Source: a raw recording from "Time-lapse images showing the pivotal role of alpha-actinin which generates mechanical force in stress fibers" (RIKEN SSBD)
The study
The authors reduce the actin crosslinker alpha-actinin in mouse C2C12 myoblasts with an shRNA against all four isoforms (a knockdown, not a knockout) and compare them with cells expressing a non-targeting shRNA. The dataset has confocal time-lapse of stress fibers, FRAP of GFP-actin, and phase-contrast migration movies on glass or soft gel.

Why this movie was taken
It is one of several recordings of a single-cell migration assay, made so that knockdown and control cells can be compared on stiff and soft substrates. This one shows knockdown cells, seeded sparsely on a 2.3 kPa fibronectin-coated polyacrylamide gel and grown overnight. Grey is phase contrast (37 C, 5% CO2); there is no fluorescence. Single panel, 25 frames, 10 min apart, 0 to 240 min; 0.441 µm per pixel, field 353 x 265 µm. No stimulus or drug is recorded. One of 7 focal planes (2 µm apart) is shown per frame; the chosen plane changes at frame 16 (150 min), so a step in focus or halo there is processing. Contrast is fixed, so bright halos may clip; drift and background are uncorrected. Stationary blurred rings or shading are probably out-of-focus material or optics (inferred), as is an instrumental cause for any whole-field brightness change.

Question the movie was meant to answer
How do alpha-actinin knockdown cells behave on a soft substrate over 4 hours, in shape and in movement, if at all?

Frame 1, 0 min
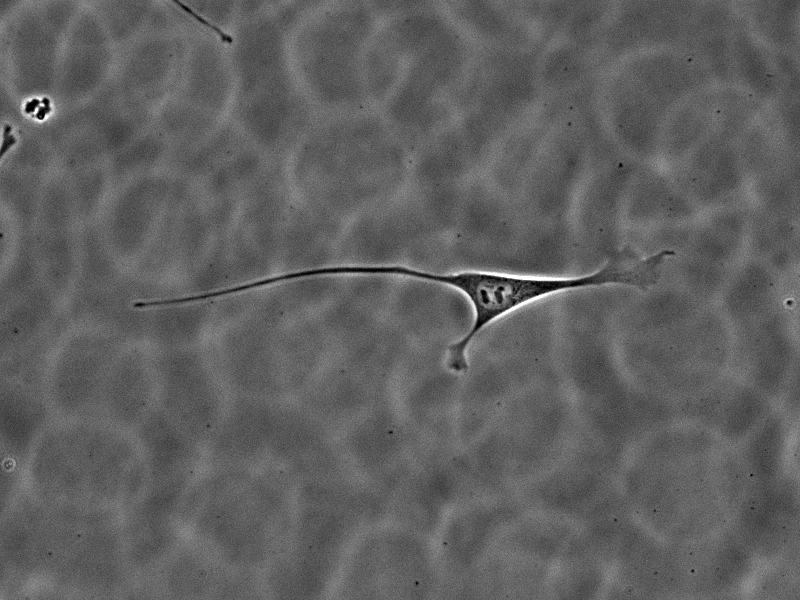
A single alpha-actinin knockdown myoblast is anchored to the soft fibronectin gel at three ends, and its shape suggests it is pulling between them. A crawling myoblast normally extends a lamella by actin polymerisation, grips fibronectin through integrins, and uses myosin II to draw the body forward and detach the rear. Alpha-actinin crosslinks actin filaments, helping stress fibres bear load and linking them to adhesions. A 2.3 kPa gel yields under traction, which in many adherent cells limits adhesion growth and spreading. The movie asks how a cell with less crosslinker holds its shape and moves here; one cell without its control cannot assign a cause.

The cell is polarised and extremely elongated, about 240 µm from tip to tip. A thin, ragged lamella fans out at one end, probably the front, while a process roughly 140 µm long trails opposite, probably a tail whose tip has not released. A shorter side branch ends in its own small fan, so a second protrusion may compete with the first. The concave edges between these arms fit tension between adhesions, though phase contrast shows neither adhesions nor stress fibres. The nucleus, with two dark nucleoli, sits in the body where the arms meet, and the cell is in interphase.

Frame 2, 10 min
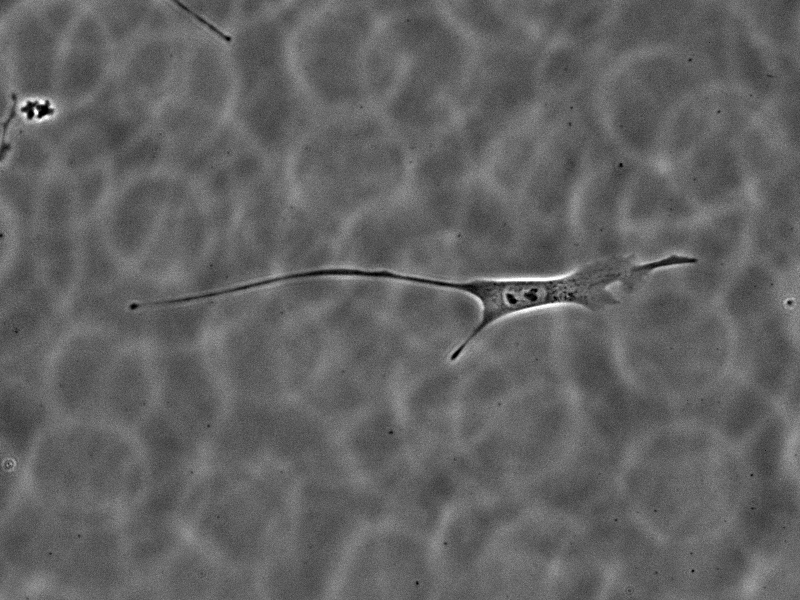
The cell is crawling toward its broad lamella, and its body moves faster than its rear can let go. The nucleus has advanced about 14 µm in 10 minutes, quick for a myoblast, while the tail tip has stayed put, so the tail has lengthened by roughly the same distance. The tail therefore probably pays out behind the body, with adhesion at its tip still outlasting the pull.

At the front, the lamella has widened close to the body and its leading tip has gained about 10 µm, consistent with actin-driven protrusion plus enough grip to draw the nucleus forward. Dark granules now fill the cytoplasm just ahead of the nucleus. The front is uneven: a cleft splits the lamella and its far end has narrowed into a dark strand, so some parts have probably withdrawn while others extended.

The side branch has lost its fan and become a thin, club-tipped process, slightly pulled in. It no longer looks like a competing front, and is more likely becoming a second trailing anchor.

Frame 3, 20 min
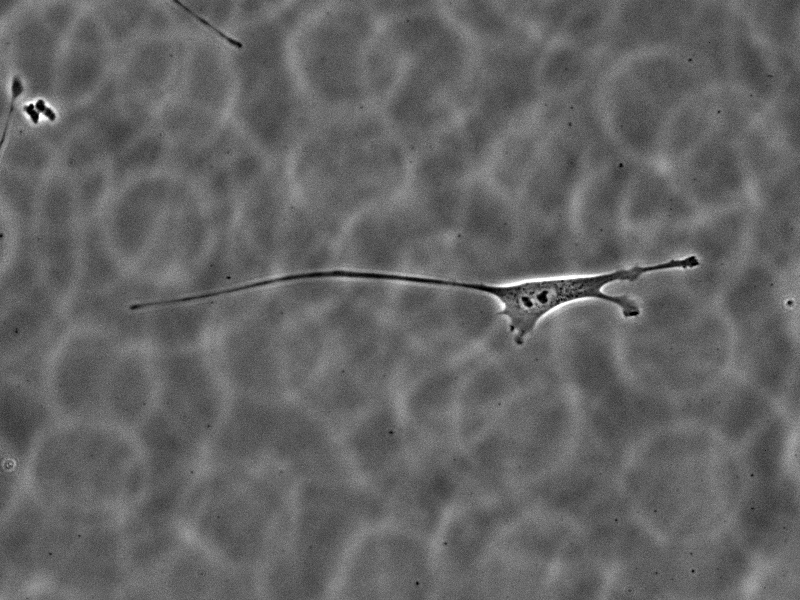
The cell has let go of one rear anchor but not the other, and its front has changed from a lamella into two narrow arms. The side branch, which the last note took for a second trailing anchor, has drawn in: its end now lies about 30 µm farther forward on a short, ragged lobe with small knobs. Its adhesion probably failed under contractile pull, although some fresh protrusion at the lobe's edge is possible. The long tail still holds at its tip and has lengthened again.

The thin sheet between the frontal lobes has withdrawn, deepening the split. The upper arm's tip has stayed put, whereas the lower arm reaches roughly 10 µm farther; both end in dark, thickened tips, probably ruffled or folded membrane. The nucleus has advanced only about 7 µm, half the previous step, so losing a rear anchor did not speed the body. Divided traction at the front and the remaining tail may both restrain it.

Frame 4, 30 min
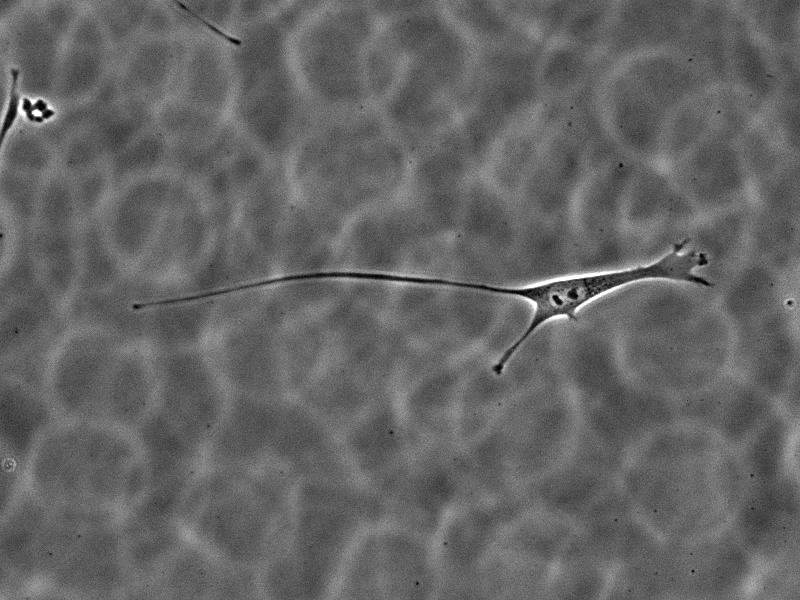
The cell has rebuilt a single front, and its body has sped up again: the nucleus has advanced about 14 µm, twice the previous step. The lower frontal arm has withdrawn, while a thin sheet has spread around the end of the upper arm, with its dark tip nearly in place and new points on either side. Actin assembly has probably refilled the front there, concentrating traction along one axis. The long tail remains pinned at its tip and has stretched further, so tail restraint now looks a weaker explanation for the earlier slowing than the divided front.

The side lobe has grown into a straight process about 30 µm long, its knobbed end reaching roughly 17 µm backward and outward onto gel that the cell did not cover at 20 min. It was therefore not simply a failed rear anchor being drawn in, as the last note implied, but a site that could protrude again, even against the direction of travel. Its taut outline suggests it has gripped the gel.

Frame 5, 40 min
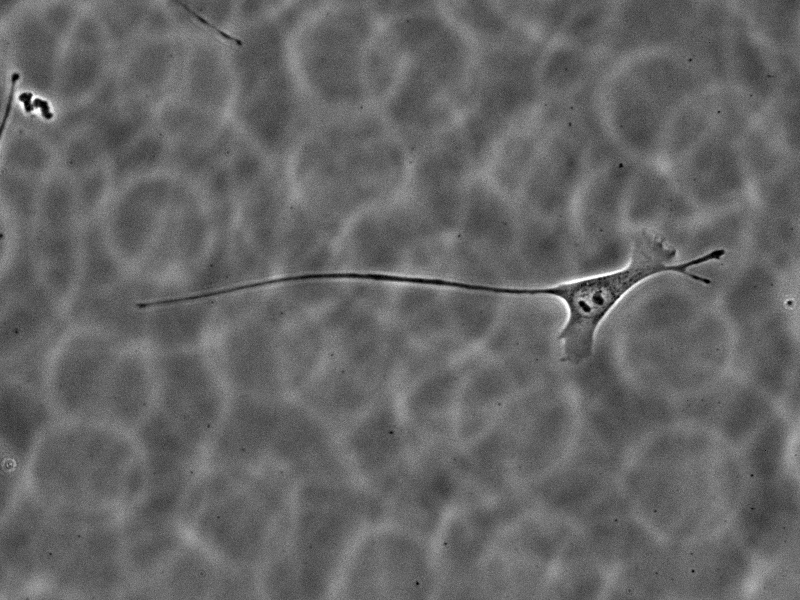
The cell has dropped its single front and now protrudes sideways from both flanks, so the front rebuilt at 30 min did not last. The sheet at the leading end has withdrawn, leaving two thin, club-tipped arms. The lower tip is still in place, but the upper reaches about 9 µm farther. Just behind them, a thin sheet with a ruffled edge has spread about 16 µm outward from the neck, and a second has opened beside the nucleus on the opposite flank, where there was only a small spur. Actin assembly has probably shifted to these new sites.

The knobbed side process has withdrawn by more than 25 µm, so any grip inferred from its taut outline was brief. The long tail's tip has slipped by only about 2 µm, and the tail keeps lengthening.

The nucleus still advanced about 12 µm with protrusion divided, which weakens the idea that a split front slowed it earlier. Probably the forward arms, or momentarily the new sheet at the neck, still hold enough traction to pull it.

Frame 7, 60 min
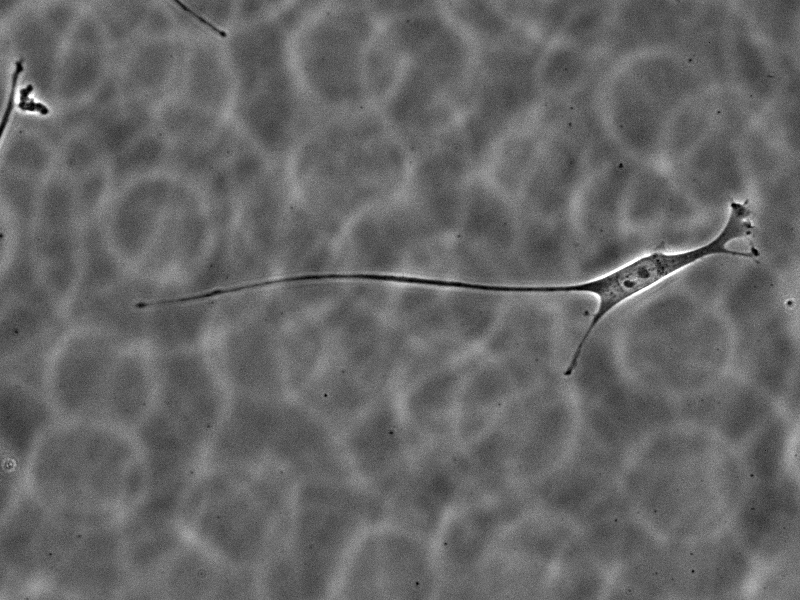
The cell has returned protrusion to its leading end and turned one of its side sheets into a second rear anchor, so the sideways protrusion at 40 min was short-lived. The neck sheet disappeared as a broad fan reopened at the front by 50 min. That fan has since withdrawn between its edges, leaving two diverging arms with dark, probably folded tips about 10 µm or more beyond the fan's margin. The cell thus repeats its cycle of spreading, then splitting.

Beside the nucleus, the other sheet narrowed to a thin process whose tip stayed fixed from 50 to 60 min while the body moved off. Adhesion there probably persisted as the lamella around it collapsed. A smaller neighbouring process has gone.

The nucleus advanced about 14 µm, then only 8 µm as the fan broke up and the new anchor came under stretch; either could slow it. The long tail's tip has not moved, and the body is now a narrow spindle aligned with travel, consistent with tension between its ends.

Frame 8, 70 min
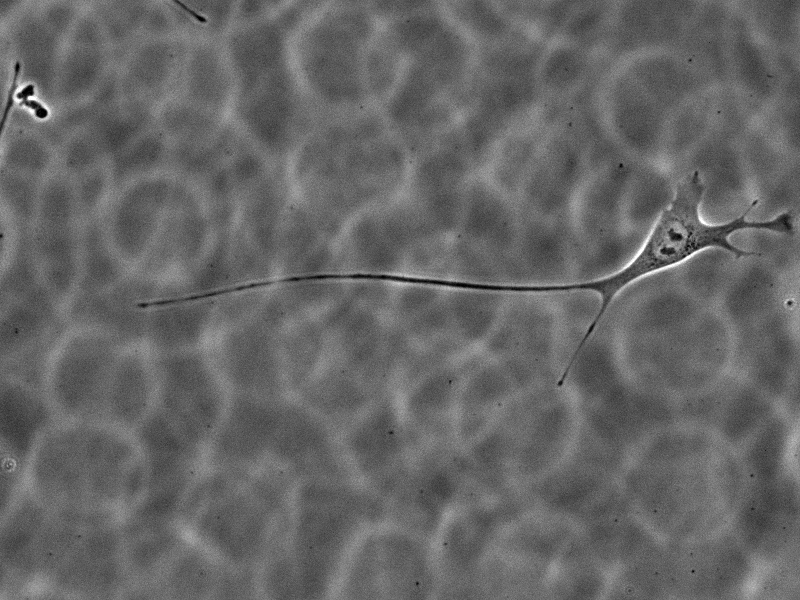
The cell has opened a large new protrusion on its flank beside the nucleus, and its nucleus has made its biggest move so far, about 21 µm. The lobe rises roughly 35 µm from where only a tiny spur stood at 60 min. The nucleus has shifted diagonally toward its base and become rounder, so traction there probably adds to the forward pull while the spindle's lateral squeeze relaxes. The dark granules still face the original front, so the cell may not have repolarised fully.

That front is also active: a club-tipped arm has pushed between the two older tips, about 15 µm beyond them, leaving thin side processes.

The rear fork has barely moved and the long tail's tip still holds, so the nucleus and surrounding cytoplasm advanced within a stretched cell. The newer rear process reaches about 6 µm farther backward, so it is not purely a passive anchor, and its hold is now a weaker explanation for the slowing at 60 min.

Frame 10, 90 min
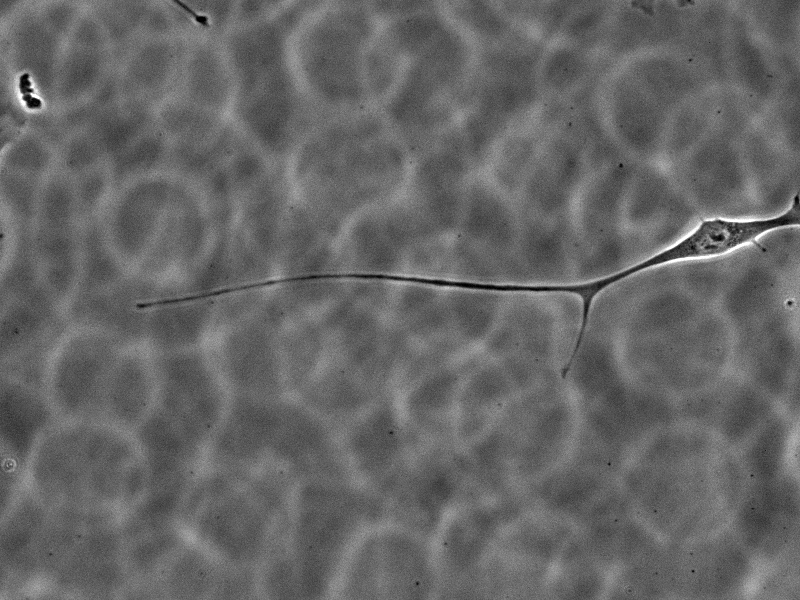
The cell has abandoned its flank protrusion and committed again to its original axis. By 80 min the broad lobe beside the nucleus had thinned to a club-tipped arm whose end reached about 12 µm farther out; by 90 min it had withdrawn almost entirely, more than 25 µm in 10 minutes. Its adhesion probably failed under contraction. The nucleus first moved toward the arm, then back toward the main axis once it was gone, supporting the idea that the flank was pulling on it. A lower frontal arm also extended about 15 µm, then shrank to a stub.

The nucleus advanced about 12 and 13 µm, and the body is again a narrow spindle, its brighter halo suggesting thickening. The leading tip is now out of view, so its protrusion cannot be judged.

The rear fork has slid about 9 µm backward while the long tail's tip stayed fixed. That shortens the tail and stretches the neck ahead, so the tail probably carries tension rather than just paying out.

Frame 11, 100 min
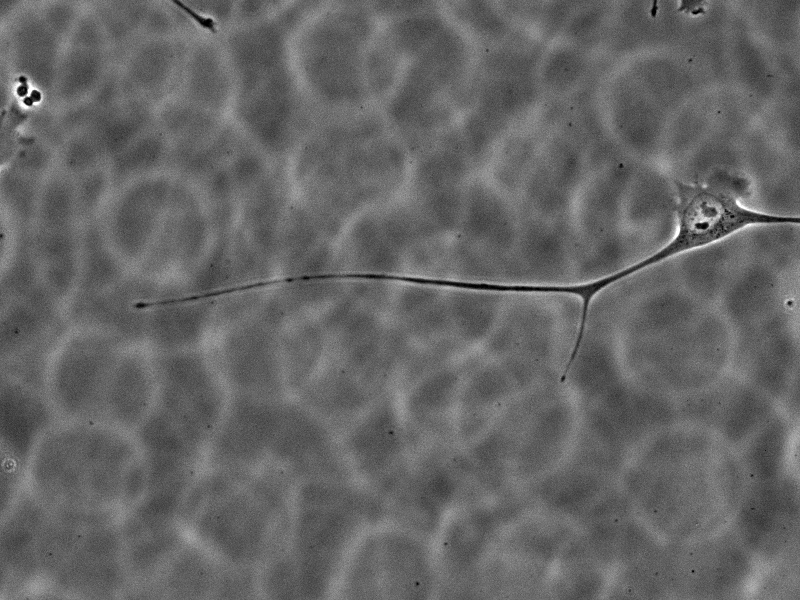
The cell has reopened protrusion on the flank beside its nucleus, so the commitment to its original axis in the last note lasted no more than one interval. A thin lobe now rises about 20 µm from the flank that had just retracted, with a dark, folded margin on its forward side that is probably a ruffle. The lost halo there and the larger, rounder nucleus fit a body that has flattened as the spindle's lateral squeeze eased.

The nucleus has shifted about 10 µm toward this lobe and some 5 µm backward, its first clear reversal. That again supports traction from the flank. The frontal stub has gone and the front arm has narrowed to a strand, so cytoplasm has probably drained from the old front. With its tip out of view, whether it still grips is unknown.

The fork and long tail tip are unmoved, so the rear stayed anchored while the body changed direction. The second rear process crept only about 2 µm outward.

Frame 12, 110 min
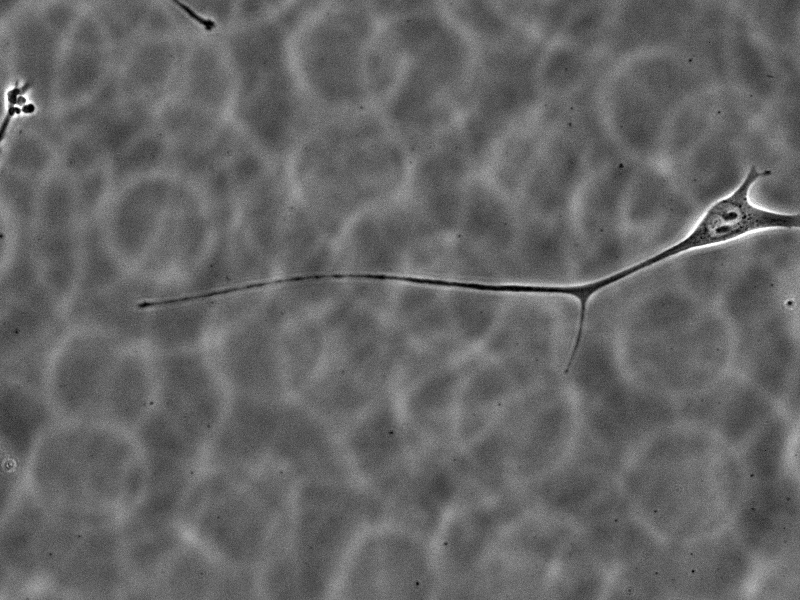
The cell has collapsed its second flank lobe into a narrow arm and turned back toward its original front, so the reversal in the last note lasted one interval. The broad lobe withdrew from its rear side, leaving a tapered arm with a forked, dark end about 15 µm forward of the earlier ruffle. Contraction probably cleared the poorly gripped sheet while protrusion continued at its forward corner. This repeats the sheet-to-arm sequence seen at 80 min.

The nucleus advanced about 10 µm, moving slightly back toward the main axis, and is again narrower within a bright-haloed spindle. The front arm has more than doubled in width at the edge of view, so cytoplasm has probably flowed back into it; the draining inferred at 100 min was temporary. Its hidden tip may therefore still grip.

The second rear process has lost its terminal knob and shortened about 4 µm, suggesting that its adhesion is weakening. The fork and long tail tip have barely moved.

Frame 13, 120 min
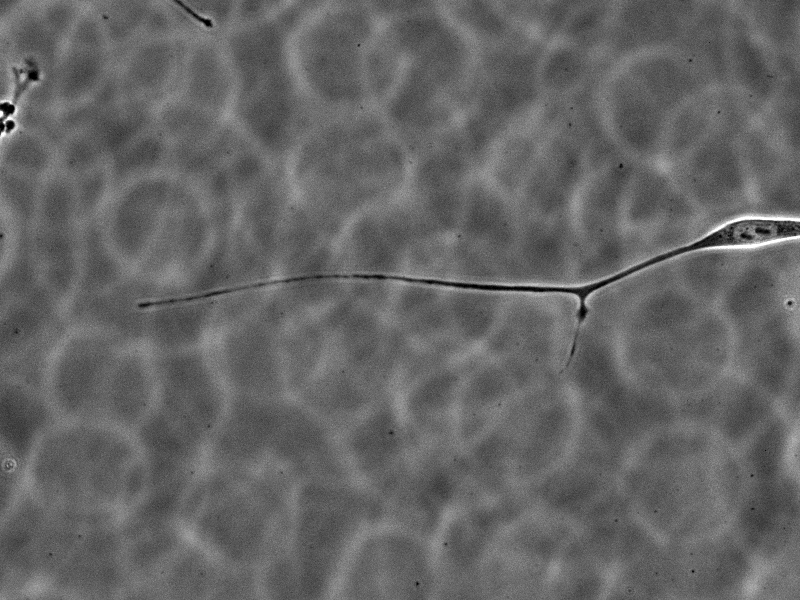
The cell has pulled in its second flank arm and is again moving along its original axis. The forked arm, nearly 20 µm long at 110 min, is gone without a stub. Contraction probably broke its grip, completing a second sheet-to-arm-to-withdrawal cycle at this flank. The nucleus advanced about 15 µm, back toward the main axis as after the first withdrawal. It is now elongated, with its nucleoli lined up along the cell, inside a narrow, bright-haloed spindle: lateral squeeze has probably returned with axial tension. The front is out of view, but this advance suggests it still grips.

The second rear process has thinned, and a dark swelling has appeared about 10 µm from the fork, while its faint tip remains nearly in place. Cytoplasm has probably drawn back along it, leaving something like a retraction fibre, which fits the suspected weakening; an outward-moving protrusive bulge is also possible. The fork and long tail tip have not moved, so the neck stretches instead.

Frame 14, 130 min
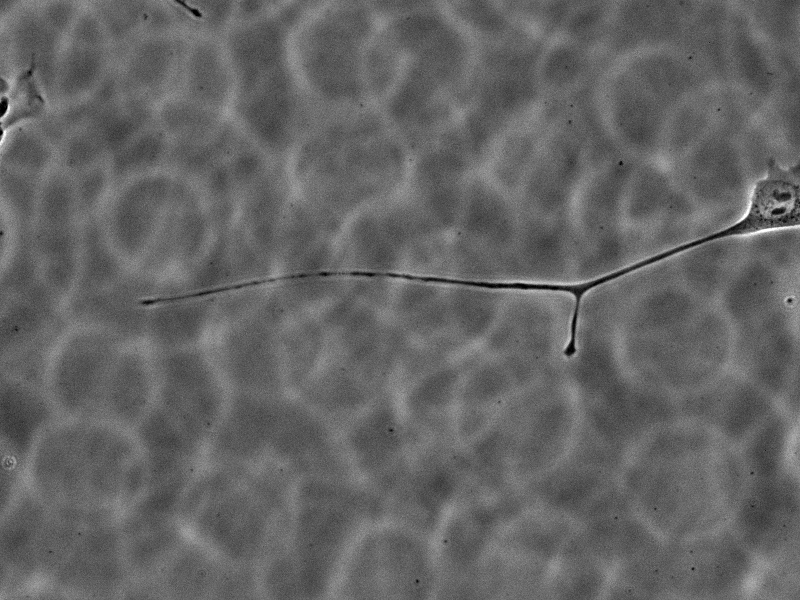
The cell has opened protrusion beside its nucleus for a third time, again breaking off travel along its original axis. A ragged sheet rises from the flank where the last arm vanished, though the edge of view cuts it off. The nucleus has moved about 15 µm diagonally toward it and become broad and round, its nucleoli no longer lined up along the cell. Flank traction probably pulled it as lateral squeeze eased; unlike at 100 min, it also kept moving forward.

The second rear process has refilled but not lengthened. Its shaft is now stout as far as a dark club about 18 µm beyond the swelling seen near the fork at 120 min, close to where a smaller swelling lay along the strand. The faint strand beyond the club has gone, so the process reaches about 8 µm less far. Cytoplasm has probably advanced along the strand to the smaller swelling while the outermost attachment failed, which fits the weakening suspected earlier.

The neck has lengthened by nearly 20 µm, while the fork and long tail tip have moved no more than about 2 µm each, toward one another, a small shift consistent with tail tension.

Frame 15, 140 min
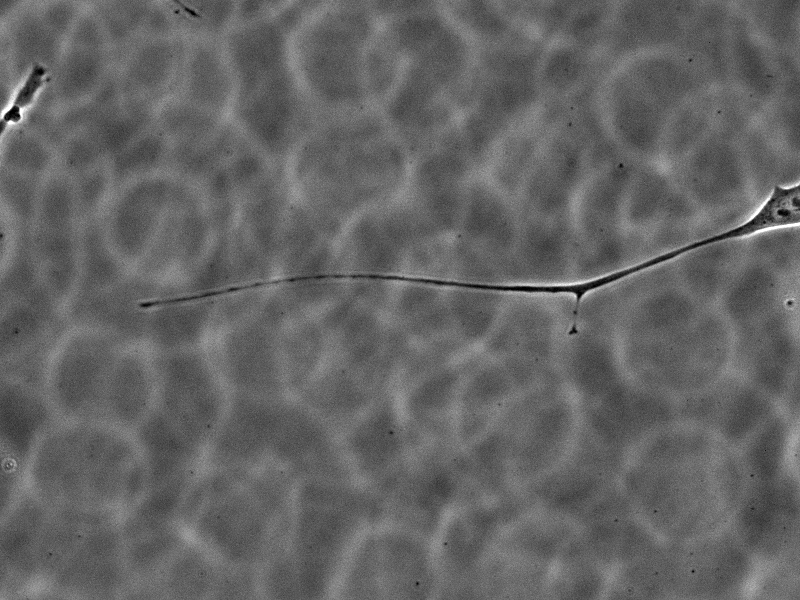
The cell has withdrawn its third flank protrusion, at least where it is still in view, and it has barely advanced. The ragged sheet beside the nucleus has shrunk by about 12 µm to one sharp point between taut, concave edges, so contraction has probably cleared it while a small attachment holds. The body is narrower and the nucleoli again lie more nearly along the cell, consistent with returning lateral squeeze. The nucleus moved only about 5 µm, as far as its cut-off outline allows, so this collapse has not yet brought the surge seen at 120 min.

The second rear process has lost a further 10 µm or so of its reach, and its stout shaft has become a beaded thread with a small forked tip. The refilling at 130 min was therefore brief: cytoplasm has probably drained back toward the fork, and the outer adhesion has slipped or failed again. The fork and long tail tip remain fixed.

At the opposite edge of view, a neighbouring cell has collapsed a fan into a narrow, dark-tipped arm, so the sheet-to-arm sequence is not unique to this cell.

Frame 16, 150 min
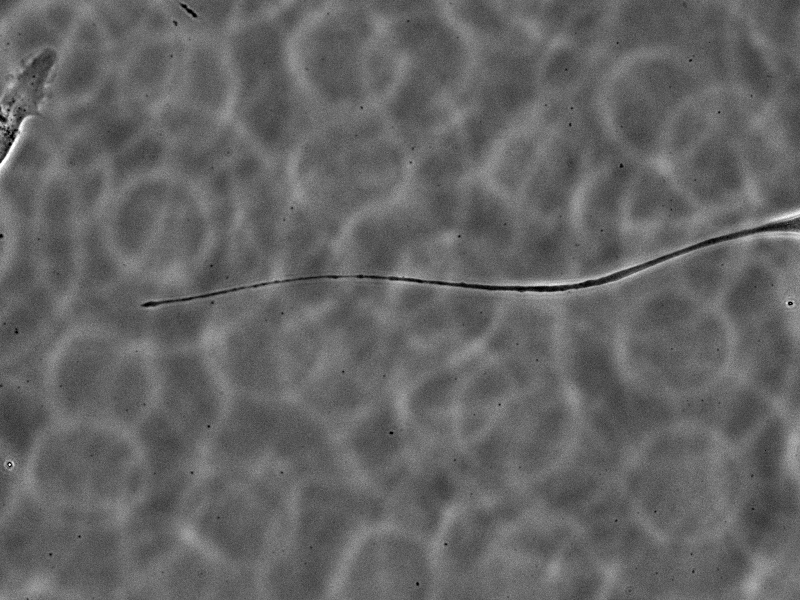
The cell has lost its second rear process and resumed travel along its original axis, so the forward surge missing at 140 min has now come. The process, about 20 µm long with a forked tip, is gone without a stub. Its weakened outer adhesion probably failed, letting it recoil into the shaft, which is slightly thicker near the old fork. The focal plane changes here, but the sharp tail makes defocus an unlikely explanation. The nucleus has left view, so it advanced at least about 14 µm, and the body's taper followed; release of this anchor may have helped, as may the flank's withdrawal.

The kink at the fork has relaxed into a smooth curve, showing that the process had been pulling sideways. The tail tip slipped only 1–2 µm. Because the tail stays curved rather than straight, it is probably gripped along its length, not just at its tip as earlier notes implied.

The neighbouring cell has re-expanded its arm into a broad lobe reaching about 9 µm farther.

